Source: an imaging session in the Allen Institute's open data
# The picture that acts partly like a blank screen: inhibitory neurons in the upper visual cortex of a mouse in training

A mouse watched eight natural pictures for an hour while 574 inhibitory neurons were recorded in its primary visual cortex. Half of those neurons were most active with the same picture, which looks like a shared favourite. But when the pictures stopped at the end of the session, the same cells became more active still. The likelier reading is that seven pictures held them down and the eighth did so only about half as much.

Such suppression is easy to miss, because many of the affected cells still answer each flash with a small rise. It shows as a sustained shift in level, underneath the flash responses. Two other influences also shift that level. Tiny body movements lift nearly every cell, and a drop of water is followed by a small dip in the cells nearest the surface, lasting about ten seconds.

## The circuit and the experiment

Cortical inhibitory neurons come in several families. Other work has shown that parvalbumin cells inhibit the bodies of excitatory neurons and somatostatin cells inhibit their dendrites. Cells containing vasoactive intestinal peptide (VIP) mainly inhibit somatostatin cells, which inhibit them in return. Layer 1, just under the surface, has its own interneurons, some of which give prolonged inhibition to the tips of excitatory dendrites (Abs et al., 2018, Neuron). Because these families inhibit one another, a stimulus that drives some of them can silence others.

In this mouse, a female of four and a half months, the calcium indicator jGCaMP8s was targeted to all inhibitory families at once. Eight planes, each 400 µm across and between 40 and 292 µm deep, were imaged about 9.5 times a second. They span roughly layers 1 to 3. The families cannot be told apart here, so every cell-type assignment below is a guess. Activity is given as ΔF/F, the fractional rise in a cell's fluorescence above its baseline.

The mouse was in training on a change-detection task. A picture flashed for a quarter of a second every three quarters of a second, and repeated for a typical run of ten seconds before another replaced it. Licking promptly after the change earned water. In the first half hour the mouse reported 75% of changes and licked to 11% of eligible repeats. In the second half it mostly gave up, and these rates fell to 15% and 2%. It never ran. The wheel only rocked as the animal shifted its body.

## Half the cells rise under one picture

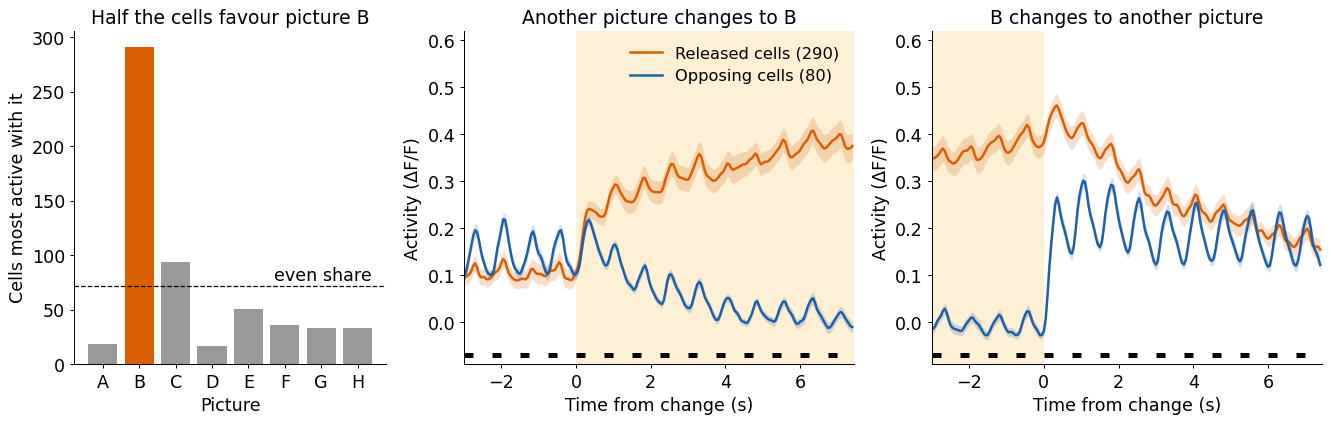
The pictures are lettered A to H here, and the odd one, catalogued as im062, is B. An even split would give each picture about 72 cells. Picture B was the best for 291, and the runner-up for 94. In 290 cells, activity with B reliably exceeded the average with the other seven. I call these the released cells, for a reason given in the next section. They made up 42% to 60% of the cells at every depth. In about 170 cells, B also reliably beat the next-best picture.

From the fifth flash of a run onward, released cells averaged 0.37 ΔF/F with B and 0.13 with the other pictures. Cells chosen from half of the runs showed the same threefold difference in the other half. All 34 runs of B exceeded the median run of the other pictures. As the middle panel shows, fluorescence rose gradually, reaching halfway by the third flash and levelling off after about six seconds. (Black bars mark flashes, and shading marks B.) Much of that slowness may reflect lingering calcium, since the firing inferred from it made about three quarters of its rise within two flashes. The step that each flash produced was almost the same with B as with the others, 0.024 against 0.022. Picture B raised the floor on which the flash responses stood.

The mouse moved no more during B than during other pictures, and the difference remained when it sat still (0.33 against 0.09). The level under B was similar after reported and missed changes, and in the working and idle halves of the session. Glow from the surrounding mesh of axons and dendrites, the neuropil, does not explain it either: with that signal subtracted in full, 252 cells still favoured B.

## The same cells rise when the pictures stop

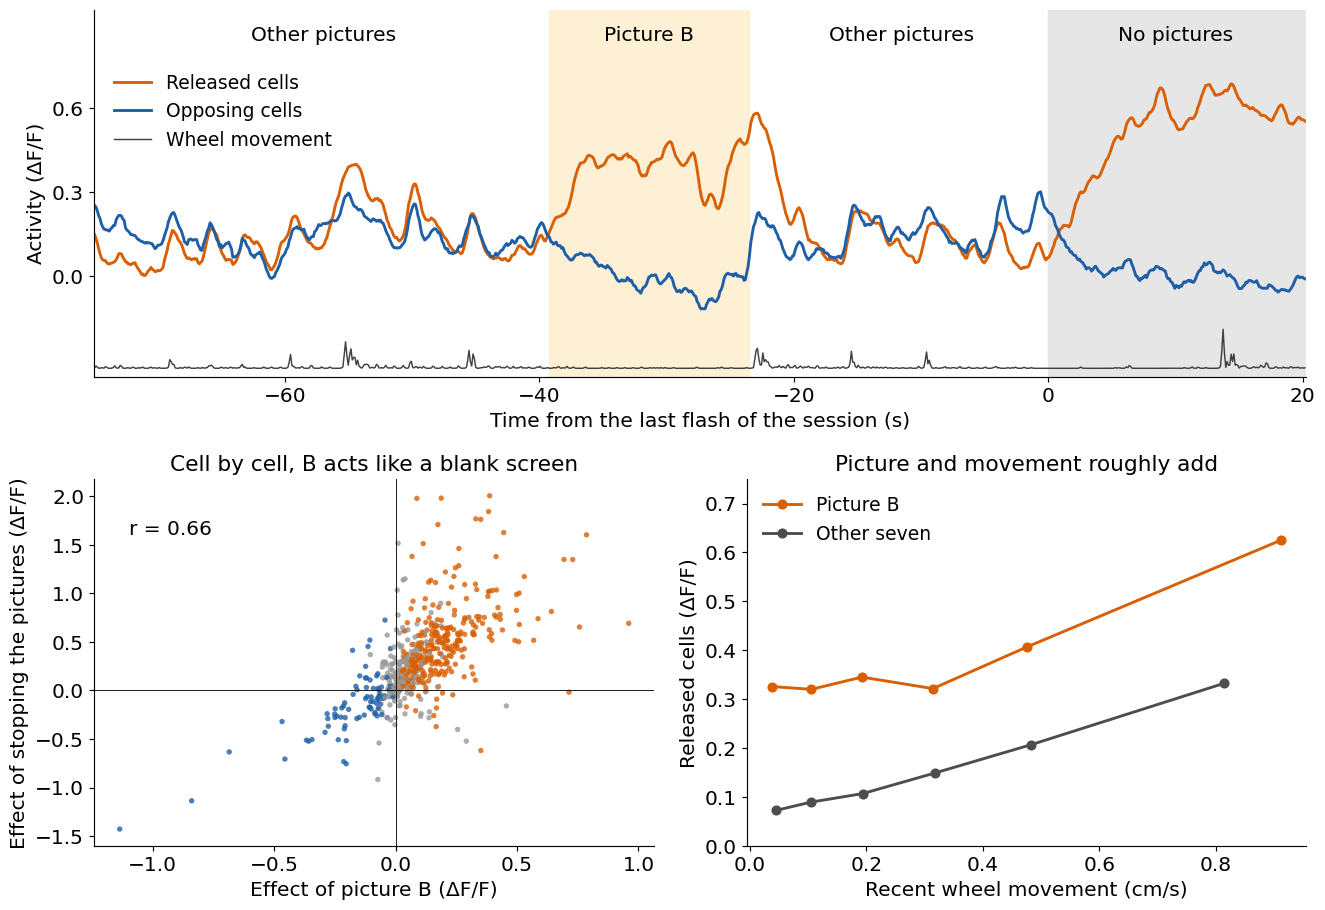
If B excites these cells, taking the pictures away should quiet them. If the other pictures suppress them, taking the pictures away should release them. The recording ran for twenty seconds after the last flash, with the mouse almost motionless and the screen presumably plain grey. The released cells climbed to 0.59 ΔF/F, compared with 0.08 during still periods with the other seven pictures late in the session. That is about twice the rise that B produced. They were halfway there in about three seconds, and 95% of them took part.

The resemblance held cell by cell. The more B had raised a cell during the first fifty minutes, the more that cell rose when the pictures stopped (correlation 0.66). No other picture resembled the blank in this way, their correlations lying between −0.40 and 0.01. The end of a task could itself alter arousal, but a second group of cells, described below, fell silent in the blank although it rose with every other sign of arousal measured here.

The only other blank, the twenty seconds before the first flash, is less clear. It gave a weaker version of the same pattern (0.49), but released cells averaged only 0.26 ΔF/F, little more than the mouse's restlessness would predict, at a time when their baseline is uncertain. So the idea that natural pictures suppress much of this population rests mainly on one short period.

There are precedents. VIP cells in this area respond to weak gratings and are suppressed by strong ones, opposite to somatostatin cells (Millman et al., 2020, eLife). In this same task, familiar pictures suppress VIP cells (Garrett et al., 2020, eLife). A small family called Sncg cells is also uniformly suppressed by visual stimuli, although the other families in that study were mostly excited (Bugeon et al., 2022, Nature). The surprise here is the extent, since half of all cells at every depth seems too many for one family.

My guess is that B has little contrast in the part of the visual field that this patch of cortex serves. The pictures were not available to check, nor were records of pupil or gaze, which could also differ with B. It was certainly not invisible. Its first flash evoked as large a population response as the average change, and the mouse reported 9 of 32 changes to B and 14 of 32 changes away from it, against 36% of changes overall.

## A smaller group does the opposite, and does it sooner

Eighty cells, 14% of the total, were reliably less active with B. These opposing cells averaged 0.17 ΔF/F with the other pictures and 0.01 with B, and they also fell to baseline when the pictures stopped. They behave like conventional visual neurons. Each flash of the other pictures raised them by 0.067, three times the step in released cells, while a flash of B raised them by only 0.024. They occurred at all depths and were most common in the deepest plane, where they made up 24% of cells.

Every change of picture, even to B, briefly lifted both groups. With that common response set aside, the opposing cells switched first. Within one flash of a change to or from B, they had made 42% to 54% of their eventual shift. The released cells had made 14% to 17%. That order fits a circuit in which strong pictures drive the opposing cells, perhaps somatostatin cells, which then inhibit the released cells. It is weak evidence, though, because calcium appears to clear more slowly in released cells. Their inferred firing still lagged, but made about half or more of its shift within that first flash.

Two results argue against a simple seesaw. Among the other seven pictures, those that drove the opposing cells harder did not push the released cells lower. And once pictures and behaviour were accounted for, the two groups fluctuated together (correlation +0.4 to +0.6, depending on how much neuropil is subtracted), with no sign that a rise in one was followed by a dip in the other. Shared excitation could be hiding an inhibitory link. Alternatively, strong pictures may withdraw excitation from the released cells by some route not seen here.

## A fidget outweighs a flash

Although the mouse never ran, its movements reached almost every cell. On 119 occasions it twitched the wheel well away from any lick or picture change, typically by half a centimetre in total. These fidgets raised 545 cells (95%) and lowered three. The mean rise was 0.10 ΔF/F, about three times the response to a repeated flash, and it was nearly equal in released and opposing cells. For the median cell, movement and picture identity each predicted a similar share of the variation in held-out stretches of the hour, 13% and 12%.

Longer bouts of shifting came with the largest events of the session. Twenty times, the mean of the whole population stayed above 0.4 ΔF/F, two and a half times its usual level, for at least two seconds. These surges lasted five seconds on average, and the wheel moved nearly four times as much during them as at other times. They did not require B, which was showing at the peak of four.

Movement and picture roughly added, as the lower right panel above shows. Released cells gained about 0.35 ΔF/F for each centimetre per second of wheel movement, whether or not B was showing. The pictures therefore shift these cells' level without shutting out the movement signal.

Displacement of the brain is an unlikely explanation, since it should brighten some cells and dim others. With the neuropil subtracted in full, 459 cells still rose. The probable source is arousal-related input, such as acetylcholine or motor feedback, which is known to modulate interneurons in this area. This session suggests that such input needs no locomotion. A mouse classed as stationary can still be passing through large changes in cortical inhibition.

## The uppermost cells dip slightly after water

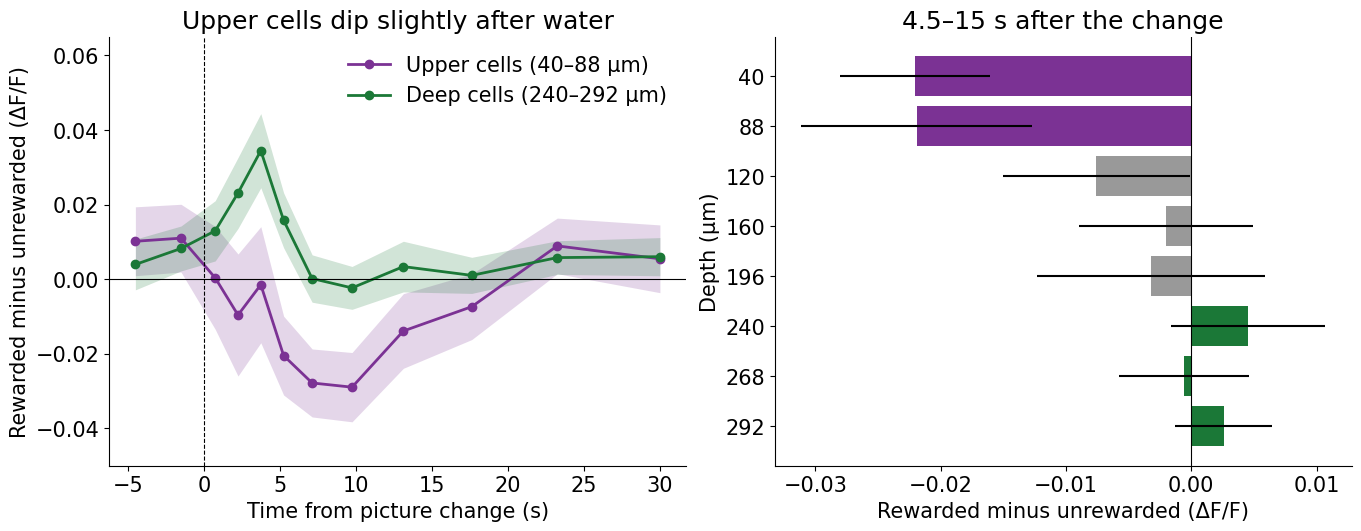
The mouse received 106 rewards. Rewarded changes differed from unrewarded ones in a way that depended on depth, with pictures, licking and movement accounted for. Deep cells, at 240 to 292 µm, rose by 0.026 ΔF/F between 1.5 and 4.5 seconds after a rewarded change, though this is hard to separate from the act of drinking. Upper cells, at 40 and 88 µm, then sank. Between 4.5 and 15 seconds they lay 0.022 below their level after unrewarded changes (95% interval 0.007 to 0.037), about an eighth of their mean activity. They had recovered by about twenty seconds. The bands and error bars in the figure show one standard error.

In that late window, 21 of the 145 upper cells were reliably lowered and none was raised, while the deep cells showed no net effect. Reshuffling the rewards among nearby picture changes produced so large a dip 3% of the time, and so large a difference between depths once in a thousand tries. The dip was clear in the first half hour (0.032) and uncertain in the second (0.013). It was about as large after the 16 free rewards as after earned ones, so it may not depend on a correct decision. The lowered cells were not especially likely to be released cells. The effect is modest: for the typical cell, knowing the reward times did not improve predictions of held-out activity.

Reward is known to activate most VIP cells across the cortex quickly (Szadai et al., 2022, eLife), which may account for the early rise. The late dip has the opposite sign and lies in or near layer 1. It may reflect a calm spell after drinking, which the wheel would not fully register. If the lowered cells are those that inhibit dendritic tips, each reward would leave those dendrites more open to feedback for several seconds. That is speculation, but it would be a useful property during learning.

## Flashes drive deep cells most, and changes register even when missed

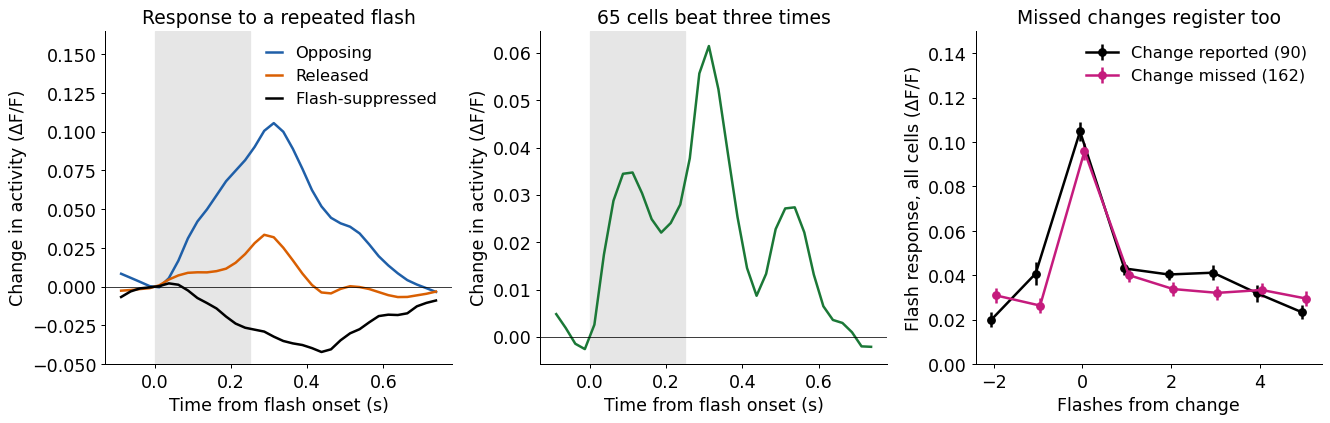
On the fast timescale, repeated flashes excited 74% of cells and suppressed 7%. The median response was three times larger in the three deepest planes than in the three shallowest (0.030 against 0.010 ΔF/F), perhaps because deep cells lie closer to the input arriving from layer 4. Most excited cells peaked about 0.3 seconds after onset, just after the picture vanished. The suppressed cells fell during and just after the picture and recovered before the next, much as reported for VIP cells. These fractions are soft, because the neuropil itself brightens with every flash. Subtracting it in full gave 49% excited and 18% suppressed, and without any subtraction only two cells appeared suppressed. The depth gradient survived full subtraction, which left the median shallow cell with no response at all.

Sixty-five cells answered a single flash with three beats, at 0.11, 0.31 and 0.54 seconds. Most lay at 160 µm or deeper. The middle panel shows them on flashes that played no part in selecting them. The spacing corresponds to nearly five cycles a second, and the third beat came when the screen had been grey for almost 0.3 seconds. Familiar stimuli are known to set off a 5 Hz oscillation in this area (Gao et al., 2021, Journal of Neuroscience), and these cells may be following it. With only one flash duration, though, an onset response followed by an offset response and a rebound would look the same.

A change of picture tripled the population's flash response, from 0.030 to 0.099, and most of the excess was gone by the next flash. This did not require any action. On 84 missed changes with neither licking nor appreciable movement, 72% of cells responded more than to repeats of the same picture, and none responded reliably less. Reported and missed changes gave similar responses, 0.105 and 0.096, and the small excess on reported changes disappeared once the accompanying movement was accounted for. Average activity just before a change did not predict the outcome. Adaptation of the inputs to the repeated picture is the likely mechanism of the change response. Since that signal persisted when the mouse stopped responding, its lapses probably arose further downstream.

## Almost no cell is silent or indifferent

Activity was dense. The median cell produced about 0.8 inferred calcium events a second, though only about 0.2 a second were larger than the noise, so this is a rough guide and not a firing rate. On a sparseness scale where 0 means equal activity with all pictures and 1 means activity with only one, the median cell scored 0.24, and only 4% exceeded 0.5. Just 18 cells had traces dominated by rare, large excursions, and 15 of these lay in the top two planes.

Broad tuning still carried ample information. Once a picture had repeated, the population identified it on more than 99% of held-out flashes, even during the grey gap. Lingering calcium contributes to this, so it is not evidence of memory. Of the 108 cells with no net response to a flash, 104 nevertheless held different levels under different pictures. Only two cells out of 574 showed neither timing locked to the flashes nor any dependence on the picture, and both varied with movement. Cells that never fired would probably have escaped detection, so this describes the visible population.

## What this session suggests

In this one patch of one mouse, an inhibitory cell's response to a flash was a poor guide to its sustained level. Two thirds of the released cells counted as excited by flashes, or about two fifths with the neuropil subtracted in full, although the group as a whole was far more active once the pictures ended. The pictures appear to shift activity from a large group of interneurons, busy when there is little to see, to a smaller group that follows each flash. Movement lifts both groups, and reward is followed by small shifts that differ between upper and deep cells. Molecular identification of these same cells, and longer blank periods within the task, would show whether the suppression is real and whether the two groups are the families they resemble.

